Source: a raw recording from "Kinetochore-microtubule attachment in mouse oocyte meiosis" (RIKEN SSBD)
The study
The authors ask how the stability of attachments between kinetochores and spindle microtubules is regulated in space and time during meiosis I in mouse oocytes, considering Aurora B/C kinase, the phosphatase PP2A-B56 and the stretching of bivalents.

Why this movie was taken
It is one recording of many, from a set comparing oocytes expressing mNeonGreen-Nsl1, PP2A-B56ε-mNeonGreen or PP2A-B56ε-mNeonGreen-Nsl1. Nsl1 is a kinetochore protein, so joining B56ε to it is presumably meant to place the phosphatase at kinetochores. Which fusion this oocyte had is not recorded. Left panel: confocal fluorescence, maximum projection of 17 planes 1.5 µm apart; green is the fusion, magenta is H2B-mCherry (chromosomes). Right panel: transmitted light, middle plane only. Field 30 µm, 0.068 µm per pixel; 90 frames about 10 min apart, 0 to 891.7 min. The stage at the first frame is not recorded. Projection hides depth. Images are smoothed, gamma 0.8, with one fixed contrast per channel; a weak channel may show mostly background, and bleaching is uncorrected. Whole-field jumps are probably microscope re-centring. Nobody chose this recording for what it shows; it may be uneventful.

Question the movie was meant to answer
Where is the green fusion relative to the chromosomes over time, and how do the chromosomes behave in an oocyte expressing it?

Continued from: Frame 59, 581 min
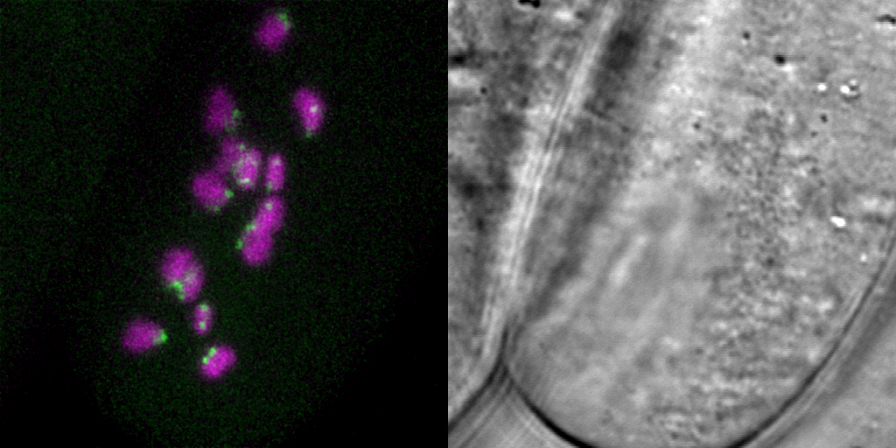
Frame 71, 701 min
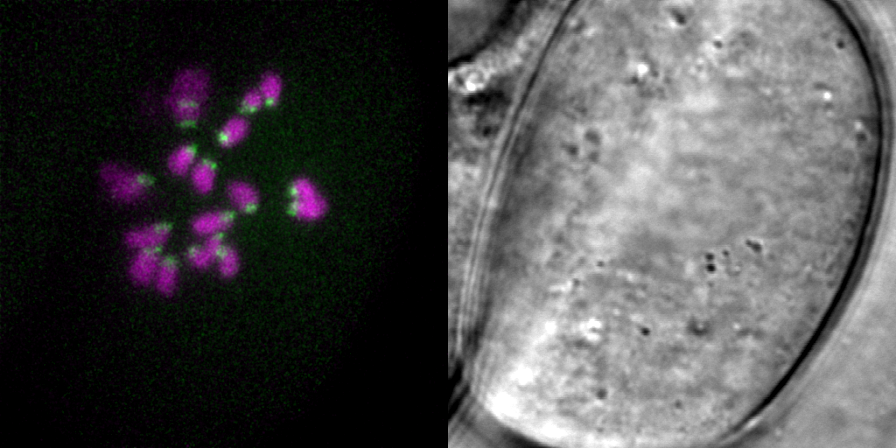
The tracked set is still in prometaphase II about 6.5 h after anaphase I, and its dyads have returned to a loose belt instead of forming a plate. The staggered column keeps regrouping to 661 min, with several dyads straying toward the cell's far end. By 681 min about 14 form a ring roughly 11 µm across, which opens by 701 min into a scattered arc about 15 µm wide. The cell outline also changes between 661 and 681 min, and dim bodies suggest chromosomes near the edges of the stack, so a column turned toward end-on could explain much of this apparent gathering.

Close groups of fusion foci again mark mostly the inward end of each dyad, and the lone right-hand body faces back toward the others. Sister kinetochores therefore probably still engage the presumed microtubule ball from the same side, weakening the earlier hint of sister biorientation. Kinetochore signal remains clear, so persistent misalignment probably reflects defective attachment or spindle organisation. If this cell is the polar body, its small cytoplasm could also be to blame; the movie cannot separate these.

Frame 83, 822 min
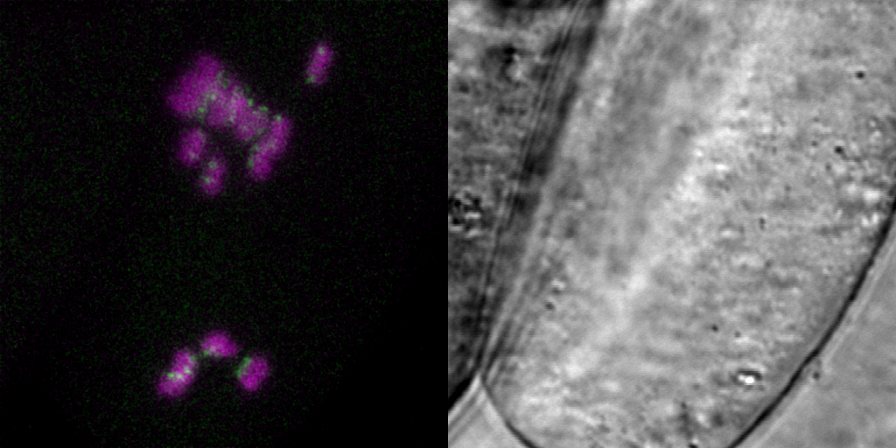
The tracked set is still in prometaphase II about 8 h after anaphase I, but its dyads now divide unequally along what is probably an elongated spindle. The belt first closes up by 721 min, then reopens by 741 min as about five dyads move toward the cell's tip. The rest pack together, and by 822 min the main cluster lies about 17 µm from four tipward bodies. One dyad seems to travel the other way: it lies between the groups at 781 min, beside the main cluster's near edge at 792–802, level with it by 812, and beyond it by 822. Such sustained one-way travel suits transport along spindle microtubules without capture at an equator. That traffic and the unequal numbers suggest failed congression rather than anaphase II.

Streaks in the granule-poor zone are no clearer than at 581 min and run parallel to the cell boundary, so they support aligned spindle fibres only weakly. The main cluster forms a short bar roughly across the long axis at 822 min, with small foci of the fusion along its edges, tentatively a partial plate with some bioriented sisters. The tipward dyads still face inward and may be held near a pole. Foci in the main cluster look dimmer, but H2B dims as well, so depth or bleaching probably contributes.

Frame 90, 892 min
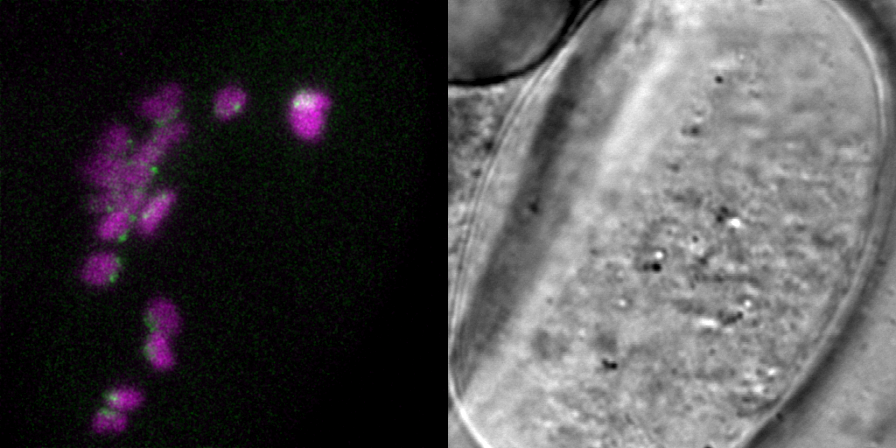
The tracked chromosomes end the movie about 9.5 h after anaphase I still in prometaphase II, and the tentative partial plate does not last. The short bar at 822 min persists loosely to 842 min, then spreads by 892 min into a ragged column about 13 µm long. Tipward dyads form two pairs, one nearer the column.

The dyad that passed the main cluster keeps moving away to 842 min. Movement of the field by 852 min reveals an outlying group ahead of it at that opposite end, which it probably joins. By 872 min the group holds four bodies with kinetochores converging on a shared centre, perhaps a pole or small separate aster. It then tightens while one dyad drifts away toward the column. This three-way scatter, with inward-facing foci, again argues against anaphase II.

The cell's rounded outline, about 25 µm wide and curving in at both ends, again suits an oversized first polar body, although only one plane is shown. The fusion still marks kinetochores, at roughly half its brightness at 511 min while H2B has also dimmed, so attachment or spindle organisation probably fails without clear fusion loss.

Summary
Oocyte meiosis I depends on kinetochores capturing microtubules weakly at first, then holding homologues under opposing tension until cohesin is cut. This oocyte broke down its nucleus at 10–20 min, and its bivalents individualised into a belt by 80–120 min, with kinetochores facing inward around a presumed microtubule ball. Homologous kinetochores splayed from about 170 min and biorientation spread at 220–240 min. Strong stretch along a shared axis followed by 301 min, but the bivalents never formed a plate, still spreading about 13 µm along that axis. Homologues were separating by 311 min and lay far apart by 321 min, with trailing chromosomes. Cytokinesis began at 331 min.

The chromosome set that stayed in view compacted by 381 min, then resolved into dyads by 441 min without a nucleus re-forming. It remained in probable prometaphase II, shifting between belt, column and scattered groups until 892 min; one dyad travelled past the main cluster toward the opposite end. The cell holding it is probably an oversized first polar body, so the oocyte's own meiosis II was mostly out of view. Spindle behaviour is inferred throughout, because microtubules were unlabelled.

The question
The movie answers this partly. Localisation is clear: the fusion marks a few clustered foci on prophase chromatin (0 min), then kinetochores at the inward ends of bivalents, brightening to 170 min, and at opposite ends once they biorient (260 min). Foci fade in anaphase, when patches appear between the sets (321 min), and are distinct again on dyads from 401 min at about 60% of their earlier brightness. Chromosome behaviour is also clear: biorientation without congression, anaphase about 5 h after nuclear breakdown, then lasting misalignment. Two sibling oocytes aligned better (about 6 and 10 µm spread along the axis) and took about 8 and 7 h, without such patches in early anaphase views; a third stayed scattered. Whether the fusion caused the difference is not answered, since every construct is unrecorded. The anaphase patches only tentatively favour a B56ε-containing fusion. The late misalignment may belong to the polar body, as one sibling's polar body was also disordered.

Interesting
1. Anaphase began without a metaphase plate (301–311 min). Tension on staggered bivalents may satisfy the checkpoint, or the fusion may silence it early. The event is fairly certain, the cause is not. Imaging Mad2 and securin in identified constructs and controls, with and without an Mps1 inhibitor, would test this.

2. The probable polar body is very large, about 25 µm wide, and its condensed dyads kept moving for hours. Division may have been too symmetric because the spindle had not reached the cortex, leaving enough cytoplasm for meiosis II activity; other mouse oocytes whose spindle fails to migrate make large polar bodies (PMC4074394). Confidence is moderate, as neither cell is fully in view. Whole-oocyte imaging with tubulin, actin and a CDK1 reporter would test it.

3. Kinetochore signal fell to about a quarter after anaphase, while H2B stayed bright, and largely recovered by 401 min. This could reflect outer kinetochore disassembly and rebuilding, or the fusion moving to the central spindle. Two siblings also dimmed around anaphase, by about half, so some loss is probably normal. Confidence is moderate, since depth affects brightness. Photoactivating the kinetochore pool and co-imaging CENP-C, a tubulin marker and untagged controls would separate these.

